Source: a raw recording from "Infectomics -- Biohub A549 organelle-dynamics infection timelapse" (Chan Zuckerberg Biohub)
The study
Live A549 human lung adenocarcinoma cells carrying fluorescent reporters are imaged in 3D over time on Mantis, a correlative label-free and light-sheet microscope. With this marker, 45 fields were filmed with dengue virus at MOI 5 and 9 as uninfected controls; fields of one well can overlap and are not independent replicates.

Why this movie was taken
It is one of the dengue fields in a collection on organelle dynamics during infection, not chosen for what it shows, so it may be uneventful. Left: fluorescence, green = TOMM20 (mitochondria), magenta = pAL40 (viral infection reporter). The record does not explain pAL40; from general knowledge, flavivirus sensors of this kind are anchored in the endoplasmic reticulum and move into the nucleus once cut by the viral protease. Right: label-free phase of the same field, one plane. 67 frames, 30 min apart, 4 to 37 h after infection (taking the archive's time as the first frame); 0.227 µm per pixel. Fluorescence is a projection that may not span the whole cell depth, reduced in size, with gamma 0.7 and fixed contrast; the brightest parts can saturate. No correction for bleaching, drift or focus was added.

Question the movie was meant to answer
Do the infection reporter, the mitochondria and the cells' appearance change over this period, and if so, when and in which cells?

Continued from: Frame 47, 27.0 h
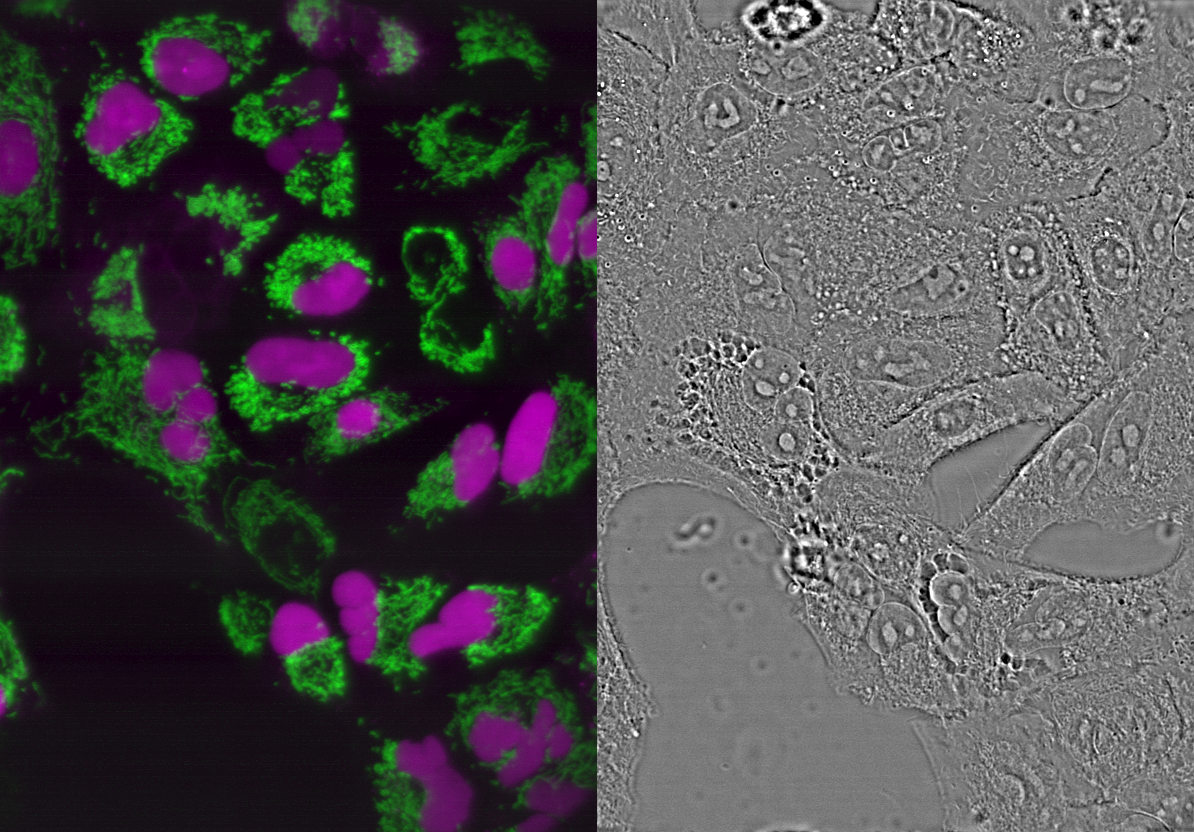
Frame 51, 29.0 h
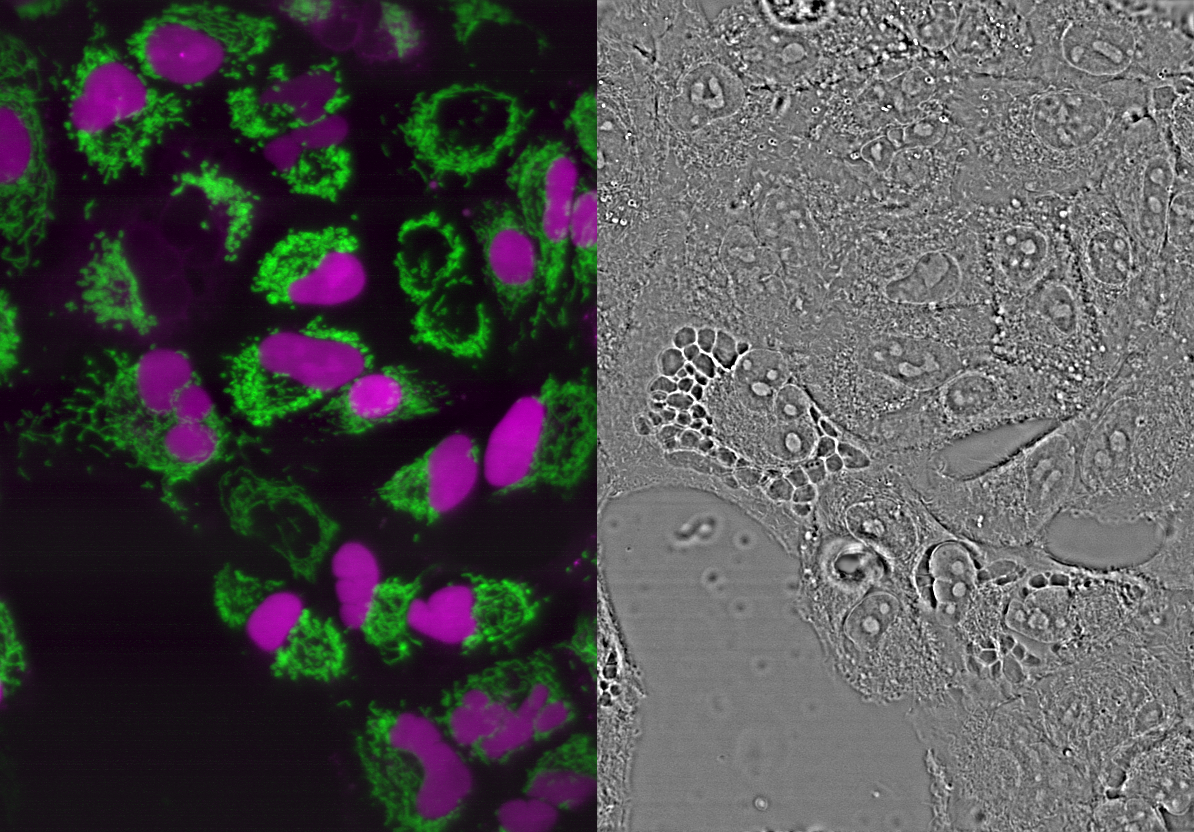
The vacuolation is progressive and shared by several reporter-filled cells. In the trinucleate cell small vacuoles enlarge into a packed honeycomb by 28.5–29.0 h, pressing against one another around a granular central region. Swelling plus fusion is likely, although individual mergers are not resolved; the closed compartments weaken the idea of gaps at a retracting edge. Its nuclei keep pAL40 and its TOMM20 stays partly tubular, with peripheral pieces sparser, so the vacuoles are not obviously swollen mitochondria.

In the lower group, the right-hand sister's vacuoles wrap the far side of its lobed nucleus, and a honeycomb patch grows between it and its right-hand neighbour. By 29.0 h that neighbour has its own vacuoles over its reporter-filled nucleus, so the response spreads from cell to cell or starts independently. The reporter-poor pair does not foam, but neither do many reporter-filled cells, so nuclear pAL40 alone does not predict this response. Similar honeycombs appear in other dengue wells but not in the two uninfected fields compared, which makes an infection-linked stress plausible; flavivirus-driven ER dilation and macropinosomal swelling both remain possible.

The elongated edge cell's nucleus, more compact than at 26 h, brightens at 29.0 h without division; crowding of the same reporter into a smaller nucleus could explain this as well as renewed cleavage.

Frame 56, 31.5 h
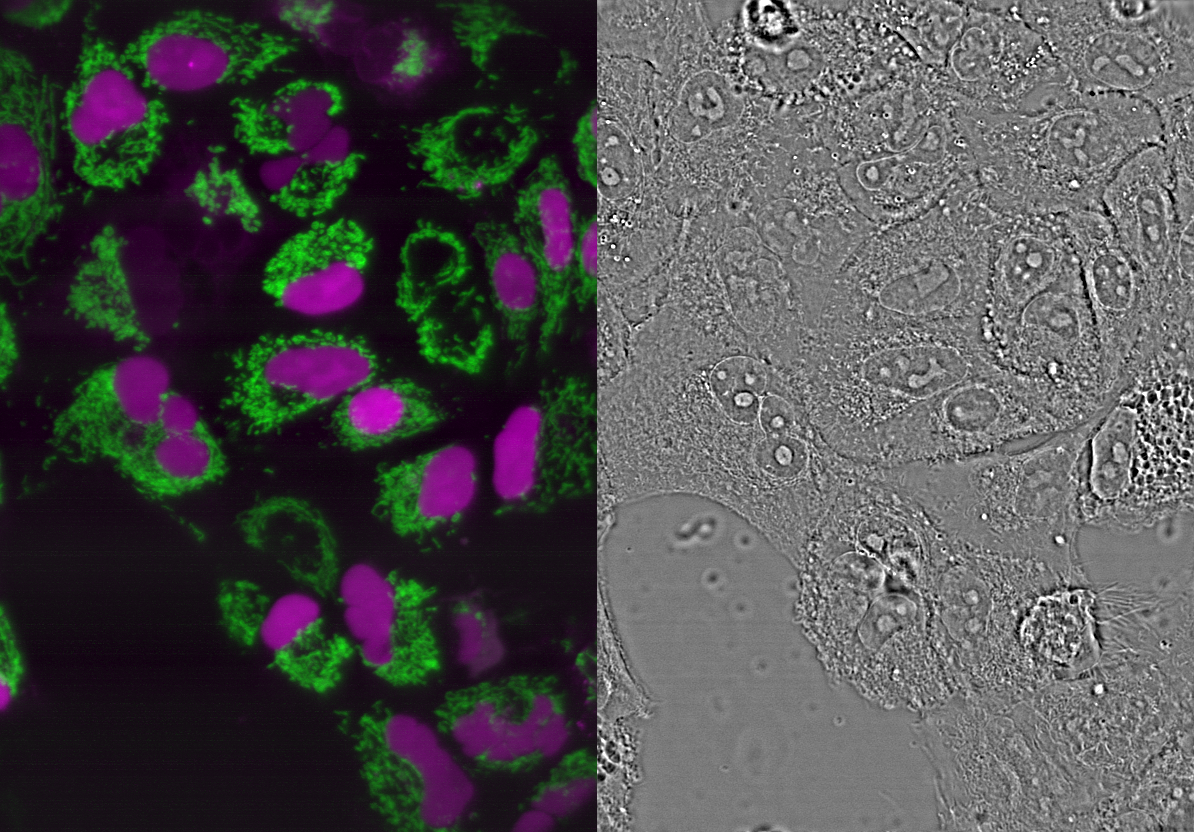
The vacuolation turns out to be reversible in two cells, while a third that had foamed appears to die. The trinucleate cell's honeycomb is still large at 29.5 h, shrinks to a few clusters by 30.0 h and is gone by 30.5 h. Its nuclei keep pAL40, and its TOMM20 network fills in again. The lower group's right-hand sister also clears the rim around its lobed nucleus by 30.0 h. Such recovery weakens a paraptosis-like reading and better fits swollen endosomes or macropinosomes that are emptied or resorbed, though relaxing ER remains possible.

The sister's right-hand neighbour does not recover. Its vacuoles draw in around the nucleus and a few remain at 31.0 h, when its nuclear pAL40 and TOMM20 are still intact. By 31.5 h it has contracted into a rough, granular body on retraction fibres, with only dim, spread pAL40 and almost no TOMM20. Death is likelier than mitosis, which left smoother spheres here, but one frame cannot decide.

The right-hand cell across the gap now foams, with fine vacuoles from 30.5 h packing its cytoplasm by 31.5 h. Its nucleus keeps pAL40, so vacuolation is transient and staggered between cells.

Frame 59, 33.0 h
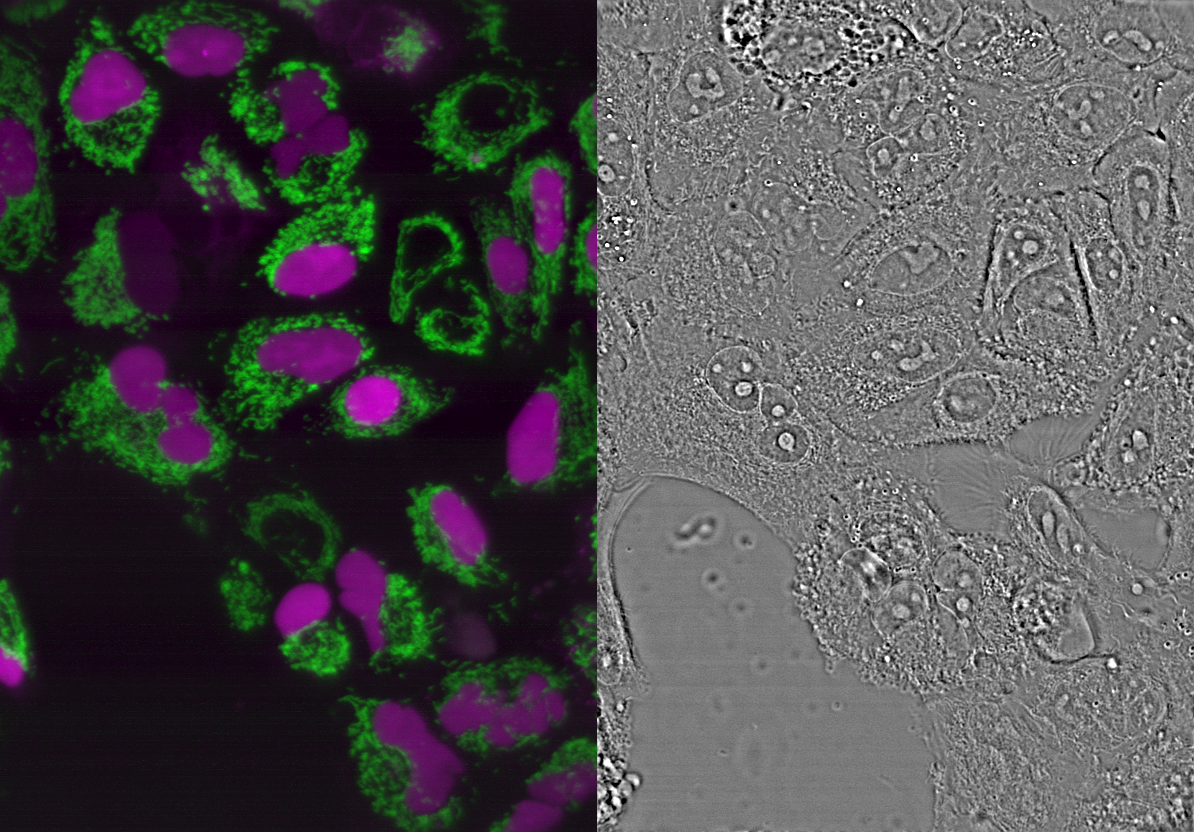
The lower group's right-hand neighbour dies, settling the uncertainty at 31.5 h. Rather than dividing, it blebs by 32.0 h and by 33.0 h is a granular remnant with a large smooth bleb, no clear TOMM20 and a fading pAL40 smear. Apoptosis or secondary membrane failure is likely; its vacuoles had not cleared before it collapsed, so they may have marked stress it could not resolve, without proving that they killed it.

The right-hand cell across the gap instead recovers. Its vacuoles thin out by 32.5 h and are mostly gone by 33.0 h, as it spreads with its nuclear reporter intact. This further recovery again favours a resorbable endosomal or macropinosomal compartment. A reporter-filled cell at the island's upper margin, beside dead debris, now vacuolates with TOMM20 still networked, so uptake of debris is possible there.

Between island and lower group, another reporter-filled cell moves away and elongates, opening a gap crossed by retraction fibres. One upper-left reporter-poor cell shows a faint nuclear pAL40 disc, too weak to call release.

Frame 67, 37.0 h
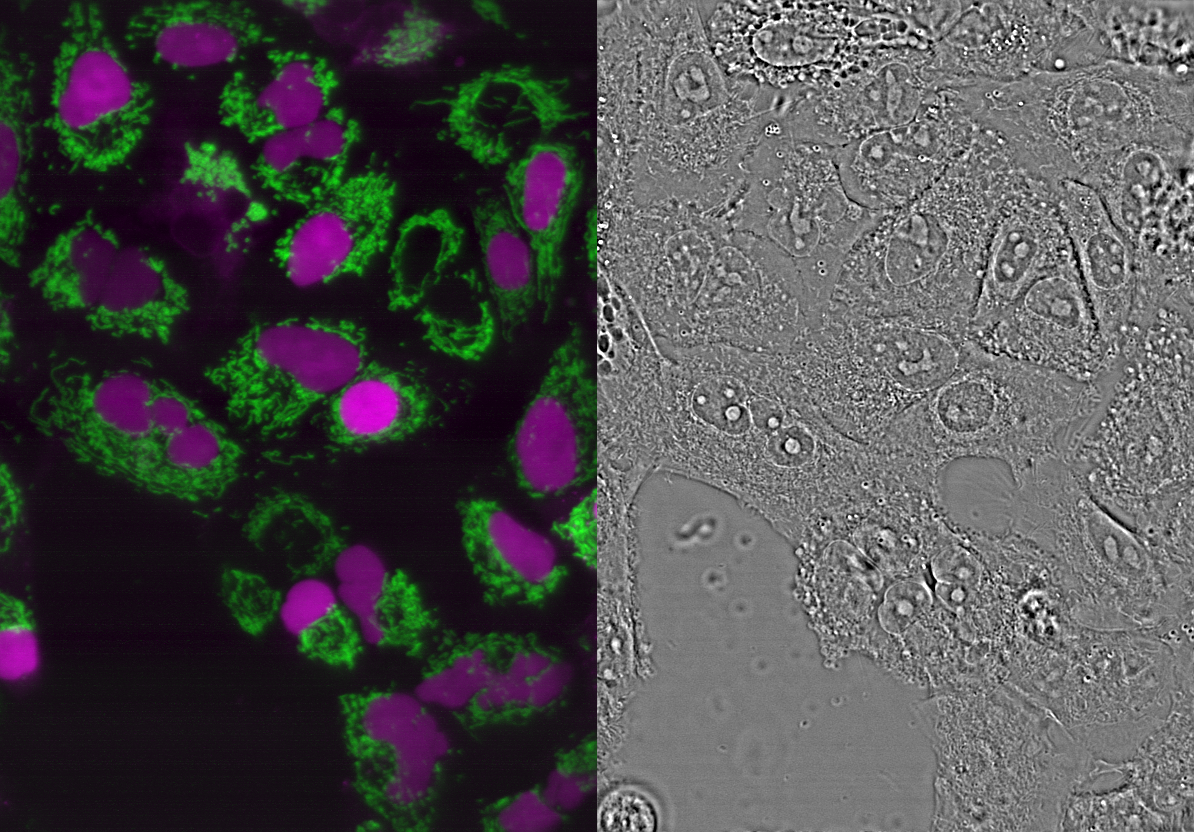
By the last frame, the A549 cells are divided between continued spreading, a late mitosis and local stress, without mitochondrial collapse. The weakly reporting cell at the island's left divides: it draws in its edges at 35.5 h as its nuclear pAL40 disc disperses, and by 36.0 h it is two contracted bodies separated by a furrow, with scattered TOMM20 dots. By 36.5 h they are flat, with two smooth nuclei refilling with weak reporter and TOMM20 relinking on the outer sides. The nuclei lie against each other at 37.0 h, so whether the daughters have fully separated is open. Mitosis is therefore still possible at 36 h after virus was added.

The elongated edge cell, now round-nucleated and bordering the closing gap, brightens further in nuclear pAL40 without dividing while its nucleus also enlarges, so total reporter grows; continued NS2B-NS3 cleavage is plausible. Across the gap, another nucleus widens and dims as its cell spreads, more likely flattening than reporter loss.

The upper-margin cell stays vacuolated throughout with its nucleus and TOMM20 intact, so not every episode resolves quickly. New granular clusters at the right edge could be dying cells or further vacuolation. Nuclei in two uninfected fields remain dark to the end, which ties the reporter gains here to infection; the deaths are too few to assign.

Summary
A549 cells move between interphase, with TOMM20-marked mitochondria networked around the nucleus, and mitosis, when the mitochondria break into dispersed dots and relink in the daughters. Clear divisions cluster between 4.5 and 20 h, with one more at 35.5–36 h; crowding or infection could explain the later scarcity. If pAL40 works as presumed, NS2B-NS3 frees it from ER to enter nuclei. At 4 h, reporter-bearing cells carry cytoplasmic haze and puncta. Nuclear signal doubles in one undivided lower-group cell by 8.5 h, climbs in the trinucleate cell from about 8 h and the small edge cell from about 10 h, and triples in the elongated edge cell between 17 and 18.5 h. A pair born near 13.5 h brightens slowly to 37 h. Meanwhile the signal in the mitochondria-rich cytoplasm falls about fivefold, against about twofold in uninfected fields, so relocation is likelier than synthesis or leakage. From 25.5 h some cells vacuolate and several recover by 33 h. Probable deaths occur at 15, 20.5, 26 and 31.5–33 h. The reporter-poor pair near the small edge cell stays dark to 37 h, and surviving cells keep TOMM20 networks.

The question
Largely answered for the reporter. Nuclear pAL40 rises mainly between 7 and 18.5 h, at different times in different cells. The frames at 4, 11 and 18.5 h show this best; the trinucleate and elongated edge cells are the strongest evidence because neither divided during its rise. Three other dengue wells fill their nuclei over similar hours, while nuclei in two uninfected fields (one well) stay dark, even after division, so the rise reports infection, although protease activity itself is not imaged. A similar dengue reporter began moving at about 8 h [PMC9640912]. The edge cell brightens again by 37 h, while the trinucleate nuclei lose more than half their signal after 19 h, perhaps through bleaching (TOMM20 halves in every field, infected or not) or reporter loss. Mitochondria change mostly with mitosis and death; no lasting fragmentation accompanies reporter release. Appearance changes through vacuolation and scattered deaths. Reporter-poor cells could be infected unseen.

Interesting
1. Vacuolation reverses. The trinucleate cell foams from 26.5 h and is clear by 30.5 h; the lower group's lobed-nucleus sister and the right-hand cell across the gap also recover, but one neighbour dies. A large cell in another dengue well foams at 26 h and is nearly clear by 28 h; the two uninfected fields show no such honeycomb. This suggests infection-linked, resorbable macropinosomes, endosomes or ER (moderately sure; identity unknown). Test with dextran uptake, Rab5/LAMP1 and ER markers, and PIKfyve or macropinocytosis inhibitors, in infected and control cells.

2. Nuclei lobe strongly, and one probably ruptures and reseals. Lobing is visible by 11 h; pAL40 leaks at 18.5 h from a nucleus with a thin-necked lobe and is back by 19 h. Weak lamina or cytoskeletal force could cause this (confident of lobing and leak, moderately of rupture). Test with cGAS or BAF and lamin reporters, actomyosin inhibition, and uninfected and reporter-free cells.

3. Nucleoli appear to round up. The trinucleate cell's irregular nucleoli at 4 h become ovals by 22 h and small compact spheres by 37 h, with similar ones in the lower group. Reduced ribosomal transcription or viral proteins in the nucleus could explain this (low confidence: single plane). Test with fibrillarin imaging, nascent rRNA labelling and NS5/capsid staining.

